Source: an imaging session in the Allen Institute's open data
# The end of a drink in mouse motor cortex

A thirsty mouse licks up a drop of water and stops. In the patch of superficial motor cortex described here, the following second is the busiest part of the trial. One set of neurons lights up about half a second after the last lick of a drink, but hardly responds when the mouse stops licking an empty port. A separate, quicker signal follows the last lick whether there was water or not. This cortex seems to distinguish "licking has stopped" from "a drink is over".

The experiment was built to study something else: whether the mouse could learn to drive one chosen neuron to earn that water. She won 95 trials in a row and then lost most of the rest. Yet the chosen neuron showed no sign of learning. It belonged to the drinking sequence, and it was most active after the reward it was supposed to earn.

## The tissue and the task

The upper layers of motor cortex combine input from the thalamus and from sensory and frontal cortex, and feed the deeper neurons that project to the brainstem and spinal cord. They also contain the upward-reaching dendrites of those deeper neurons. The rhythm of licking is generated in the brainstem, while cortex helps to start, aim and adjust it.

Calcium signals were imaged about 19 times a second, 125 micrometres deep in the primary motor cortex of a four-month-old female mouse. The experimenter picked 20 sites in a field about 0.4 mm wide. Nine were large enough to be cell bodies or parts of them (37 to 102 square micrometres). Ten were small enough to be dendrites or axons (7 to 21), and one was in between. Response sizes below are percentages of baseline fluorescence.

The mouse carried a genetic handle for noradrenaline neurons and had received virus both in the cortex and at the coordinates of the locus coeruleus, the source of cortical noradrenaline. Those neurons have no cell bodies in cortex, so the large sites are presumably local neurons of unknown type. Small sites could include noradrenergic axons, but none can be identified as one.

Each trial began with a water port withdrawing and a sound. Whenever the chosen neuron, the "conditioned cell", was brighter than a fixed threshold, the port stepped closer, about a third of a second later. The brighter the cell, the faster the steps. Ten steps within ten seconds brought the port to the point where a lick released water. After a reward, the next trial waited for the cell to fall quiet. Following two brief attempts with harder settings, the main run lasted 23 minutes and gave 107 rewards in 130 trials. The mouse's earlier training is not known.

## Cells hand over to one another through a drink

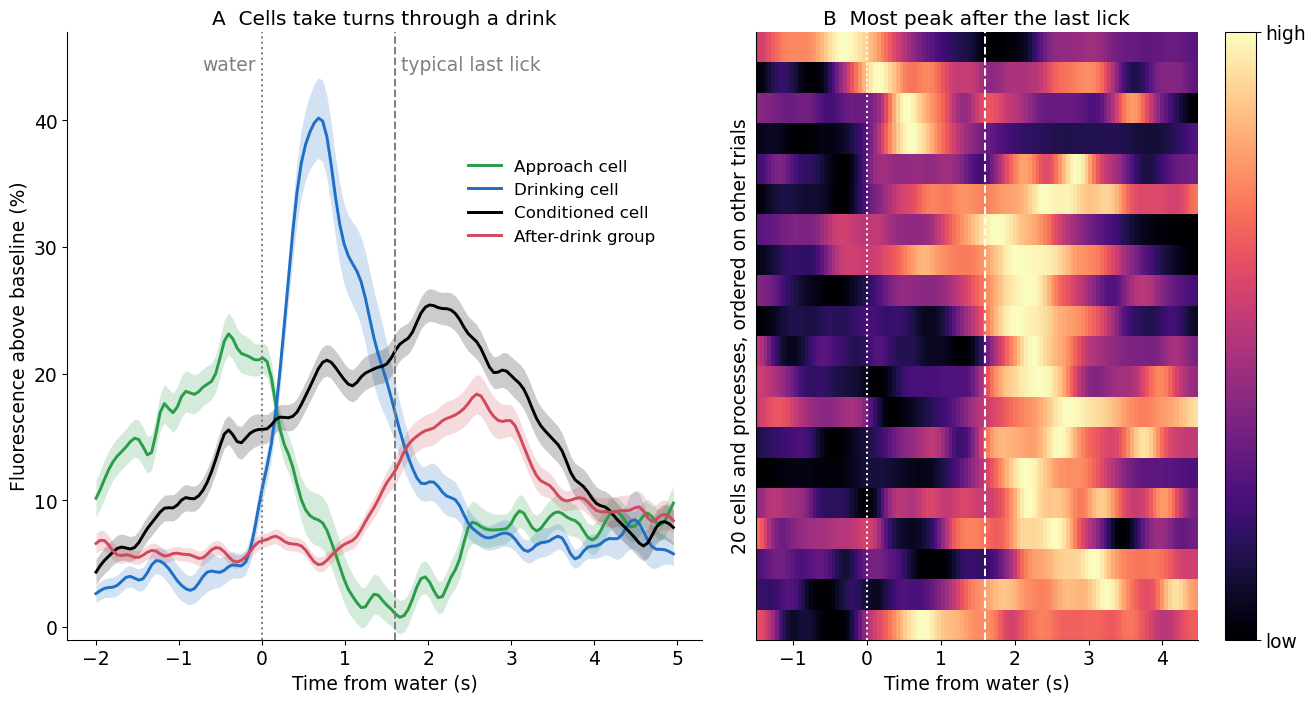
The tongue typically first touched the approaching port 0.5 s before the water came. Licking ran at about six per second and ended a median of 1.6 s after the water. All 20 sites varied with this episode more than they did around arbitrary times, but they did not vary together. (Shading in the figures shows standard errors.)

An "approach cell" peaked 0.4 s before the water. It then shut down, falling from 21% above baseline to 2% while the mouse drank. A "drinking cell" took over, peaking at 40% about 0.7 s after the water. Most of the field came later still: 15 of the 20 sites peaked after the typical last lick, mostly 2 to 3 s after the water, although three small ones were mainly recovering from a dip. The broad division into early and late sites held across separate halves of the trials, though the fine order among the late ones was unreliable.

A few cells were enough to tell which of four moments the mouse was in: waiting for a trial, reaching for the port, drinking, or just finished. On held-out trials, where chance is 25%, the best single site gave 42% correct. Four well-chosen sites gave 70%, eight random sites 60%, and all twenty 77%. The average brightness of the sites gave only 43%, so most of the information lay in which cells were active.

The brain itself shifted by about a micrometre during drinking, and that motion alone identified the moment 50% of the time. With the motion subtracted, the cells still gave 67%. Motion was measured only once a second and may colour the weaker signals, especially in the smallest sites, but it is unlikely to account for the sequence.

The likely basis is that neighbouring neurons receive different mixtures of motor commands and feedback from the mouth. Reaching for a spout and taking in water use the tongue differently, and the approach cell and drinking cell appear to sit on opposite sides of that switch.

## A group of neurons waits for the last lick

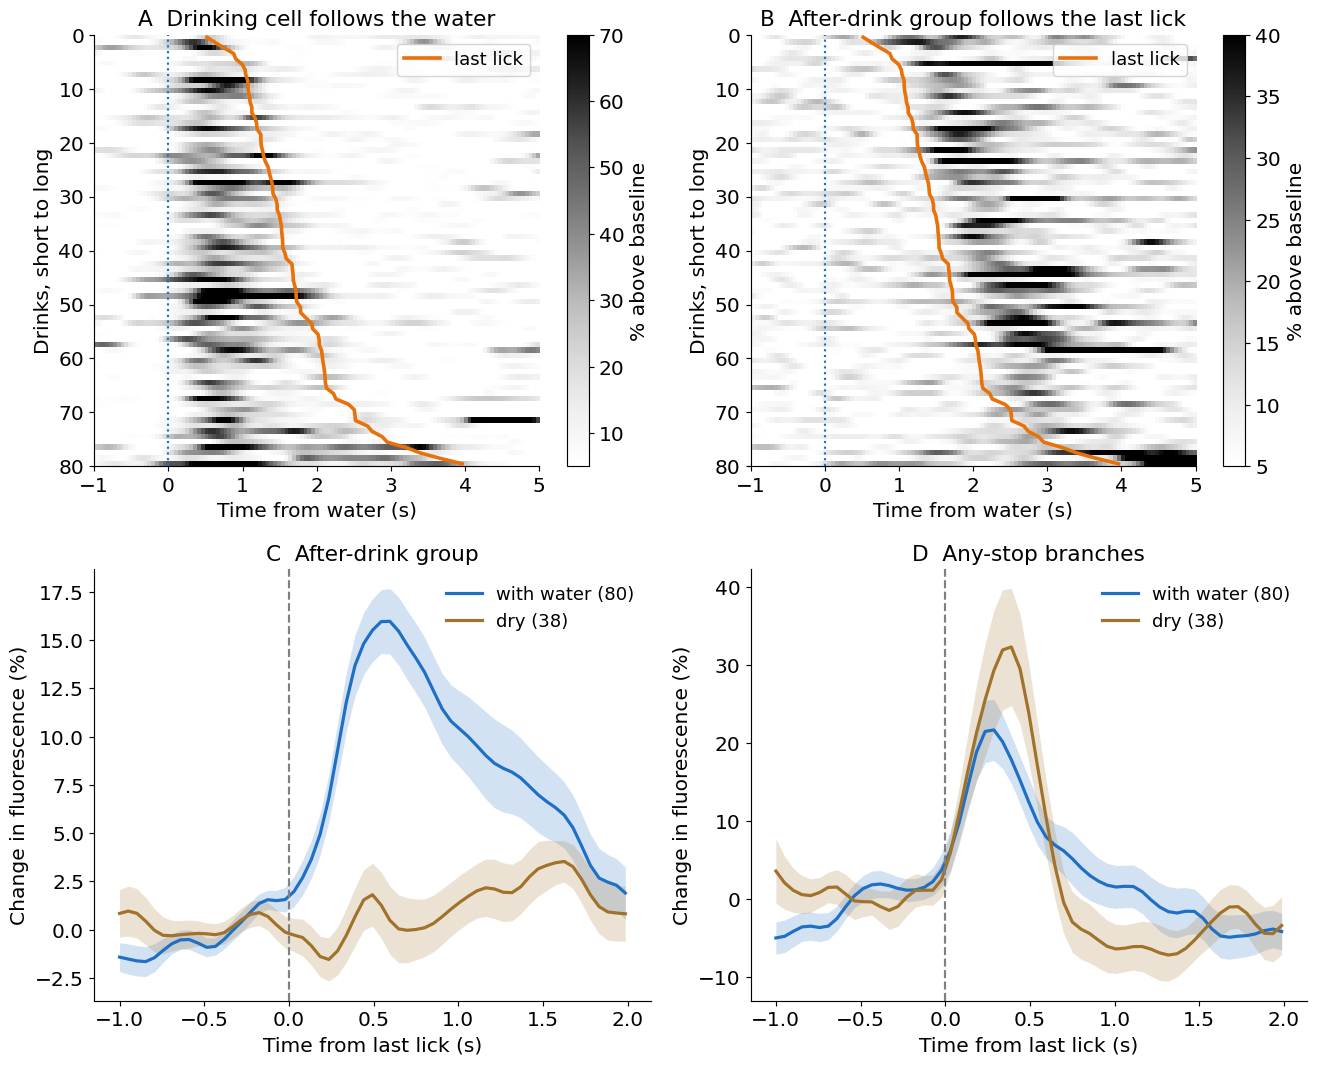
Late activity could be a slow response to water, or a response to stopping. Drinks varied in length, which separates the two. In 80 drinks followed by a clear pause, licking ended between 0.5 and 4 s after the water.

Eight sites brightened significantly once licking ended. Four of them, all of cell-body size, acted as an "after-drink group". Together they rose by 12.5% from the second before the last lick to the second after it, with a rise in 88% of drinks. The strongest member rose by 22%. Three members peaked 0.5 to 0.7 s after the last lick. The fourth peaked at 1.4 s and was not reliably timed to it.

For each extra second of drinking, the group's peak came 0.83 s later (95% interval 0.60 to 1.01). The drinking cell's peak moved by only 0.08 s. When drink lengths were swapped between trials, the group's apparent stop response fell to 4.8%, and none of 1,000 such shuffles matched the real value. These neurons follow the end of the action far more closely than the time since reward.

They were not simply coming back into focus as the brain settled. The group rose well above its level before the drink. Even when the brain lay within half a micrometre of its resting position, the group stood at 16% above baseline after a drink, against 7% at other still moments. The strongest member's signal did vary with displacement, however, so its biggest events probably came with some body movement.

Activity timed to the end of drinking has been reported in motor cortex in this same task (Daie and colleagues, bioRxiv, 2026). Cerebellar Purkinje cells ramp up hundreds of milliseconds before a lick bout ends (Gaffield, Sauerbrei and Christie, eLife, 2022). The cortical group here rises mainly afterwards, which makes it a poor candidate for the command to stop. It more probably reports the stop, or takes part in whatever the mouse does next.

## Two stop signals, one of which skips dry licking

The mouse sometimes returned to lick the empty port between trials. After 38 of these dry bouts, the after-drink group changed by 0.0%, against its 12.5% after real drinks.

Three small sites, the "any-stop branches" in the figure, behaved differently. They rose by 11.7% after a drink and 13.7% after a dry bout, with no detectable difference. Their response was also earlier and briefer, peaking 0.3 to 0.4 s after the last lick and largely gone by 0.8 s. The eighth stop site, also small, likewise responded to both kinds of bout (11% and 10%).

Dry bouts were shorter than drinks and came mostly early in the session. Still, the after-drink group responded fully to short drinks (12.3%, typically 12 licks) and not at all to long dry bouts (−0.1%, typically 10 licks). In 19 trials that held both kinds of bout, it gave 9.7% against 0.4%. Allowing for bout length and time in the session together weakened the contrast, and it stayed significant on only one of two tests. Dry licking was also slower, shifted the brain half as far and typically ended only 7 s after a reward. Water is the simplest explanation, but vigour or a recent response could matter too.

One guess is that the quick signal reflects the tongue's withdrawal, or a copy of the command that ends any bout. The slower one may accompany swallowing, cleaning the mouth or resettling the forepaws. Only tongue contacts were measured, so these acts cannot be told apart. Nothing here requires an abstract signal of reward.

## The field holds small teams, and some sites are probably one cell

Neighbours shared little overall. The typical pair of sites correlated at 0.05, and the strongest common pattern carried only 14% of the variance. Measurement noise lowers both figures, but even after correcting for it the typical correlation was about 0.1.

Against that background, the three any-stop branches stood out. These noisy sites correlated at 0.3 to 0.4, or 0.73 to 0.97 once noise was allowed for. Another pair of small sites reached 0.91 on the same basis. The simplest reading is that each set consists of branches of one neuron. In visual cortex, calcium events are known to spread through the whole dendritic tuft of a deep pyramidal cell (Francioni, Padamsey and Rochefort, eLife, 2019). The 20 sites therefore probably represent no more than 17 neurons, and the quick stop signal may rest on just two.

The after-drink sites were less alike, at 0.64 or below, and at least two are separate neurons. In drinks after which the strongest member did not respond, the second still rose by 9%. The two weaker members stayed flat in those drinks, so they are either recruited with the strongest or catch some of its light.

With the average effects of licking, reward and motion removed, the four still fluctuated together. Their uncorrected correlation was 0.21, against 0.03 for a typical pair. The conditioned cell and two partners formed a second team, at 0.27. The conditioned cell shared almost nothing with the after-drink group (about 0.05).

Each team may have its own common input or mutual connections, although stray light between close neighbours could contribute. A single wave of arousal sweeping the field would not produce this separation. The positions of the sites were not available, so whether teams cluster in space is unknown.

## The drinking cell fades while the stop signal holds

The drinking cell's response to water fell by more than half during the winning streak, from 46% in the first 20 trials to 20% in trials 76 to 95. Licking in the first second after water was unchanged, at about 6.5 licks. Over the same trials the after-drink group went from 13% to 18%, with no reliable trend, and the approach cell doubled its activity before the water, from about 15% to 31%. A general loss of signal therefore cannot explain the decline.

The act of drinking was itself changing. Drinks shortened from 2.0 s in the first half of the streak to 1.5 s in the second, and the brain's shift during a drink grew from 0.7 to 1.3 micrometres. Larger shifts went with smaller responses. Allowing for them weakened the decline without removing it (its rank correlation with trial number went from about −0.4 to −0.27).

The drinking cell also responded to dry licking, but less: 13%, against an average of 32% with water. Its fading could reflect a change in posture or tongue force that a contact sensor would miss, as well as waning thirst or habituation. This is a result from a single neuron.

## The conditioned cell peaked after its reward and showed no learning

The conditioned cell rose and fell slowly, without the isolated large bursts seen in the drinking cell. It climbed as the port approached, kept climbing through the drink, and peaked at 25% about 2 s after the water. It averaged 10% while it was moving the port and 21% in the three seconds after reward, and the later period was higher in 95 of 107 rewarded trials. It also rose by 9% during dry licking, when its activity earned nothing. With or without water it crested around the last lick, so it seems to follow licking more than reward.

The cell and one partner did give a brief response to the start of a trial, of 5 to 6%. But during the winning streak the periods in which it controlled the port took up 20% of the time and held only 10% of its above-threshold signal. The rules contribute to this imbalance, since control began only when the cell was quiet and ended once it had done enough.

Its success came from lenient settings. The threshold was initially just 4% above its baseline, when noise from one image to the next was about 11%. The port had also been made three times as sensitive to any excess as in the preceding attempt. Passing the recorded signal through a simple model of the port reproduced whether the port arrived on 129 of 130 trials, so other conditions can be replayed.

A perfectly steady cell with the same baseline and noise would have won virtually all of the first 60 trials. It would have won only about 30% at the earlier sensitivity, or 40% had it rested 6% lower. It would have taken about 3.2 s, against the real 1.4 s, so real activity added speed. But trials started at random moments would have been won at least as quickly as those started at the cue.

Just before the main run, with a higher threshold and the less sensitive port, the mouse had won one trial of eight. The same activity would have won all eight under the new settings. Conversely, the old settings would have cut the 95 straight wins to four. The leap in performance needed no change in the brain.

Nor did the cell change in the expected direction. Its activity showed no trend over the streak, either in the first second of the trial or in the last second before reward (rank correlations of 0.08 and 0.09). This contrasts with the average outcome of the task, in which conditioned neurons roughly double their response within 40 trials (Daie and colleagues, bioRxiv, 2026). A likely reason is that reward here hardly depended on what the cell did, leaving little to reinforce.

## A dimming field and a quieter cell ended the streak

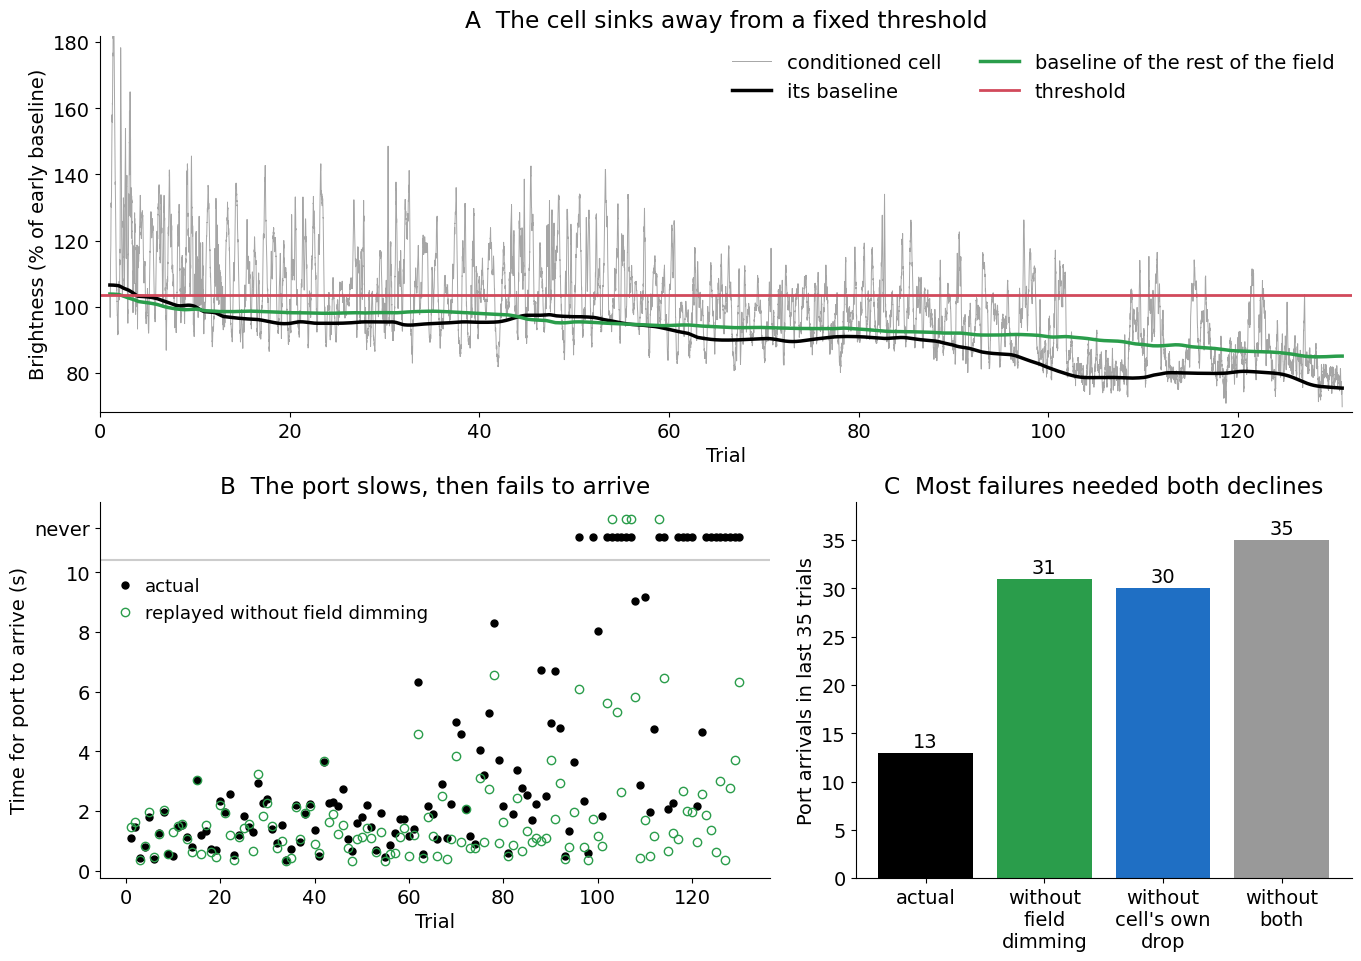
The port's travel time lengthened from 1.2 s in the first 20 trials to 3.0 s in the last 20 of the streak. In the final 35 trials the port arrived 13 times, and the mouse drank on 12. By then the other sites had dimmed by a median of 12%, probably through bleaching, although falling background activity could contribute. The conditioned cell's baseline had fallen by about 20%, leaving the unchanged threshold 30% above it.

Removing only the dimming common to the field abolished the slowing during the streak in replay, and brought the port in on 31 of the last 35 trials. But removing only the cell's own additional drop did about as well, with 30 arrivals. Most failures therefore needed both declines. A replay cannot say whether the mouse would have drunk.

The cell's additional drop looks biological. With the common dimming removed, it sat 6% below its early baseline during missed trials. During late drinks it still reached 19% above that baseline, compared with 24% early on. It could still be driven, but it now spent long stretches quiet. The mouse may have been growing sated: her dry licks had dwindled from 14 per trial to about one by the end of the streak, and on one late trial she ignored a port that had arrived. Late wins also tended to come in runs. A win followed 7 of 12 wins but only 5 of 22 misses, a suggestive difference on so few trials.

The task may have formed a loop, in which the approaching port engages the mouse, engagement raises the cell, and the cell brings the port closer. Early on, noise was enough to start that loop. Later it needed a real rise in activity. Slow swings in arousal would produce similar runs, and noradrenergic axons in cortex are known to track arousal (Collins and colleagues, eLife, 2023). Neither pupil size nor noradrenaline was measured here, so both accounts remain guesses.

## What this patch of cortex shows

In one session in one mouse, a small hand-picked sample of motor cortex divided a simple act into reaching, drinking, stopping and having drunk. The fractions should not be taken as typical of the area. The firmest result is that at least two neurons, and several fine branches, time their activity to the end of a drink, however long it lasts. The two neurons probably depend on water, and the movement or sensation behind their signal is unknown. The neuron wired to the reward kept its place in this sequence throughout. The mouse's score was set largely by how far its resting brightness lay from the threshold, a gap that widened as the field dimmed and the cell grew quiet.

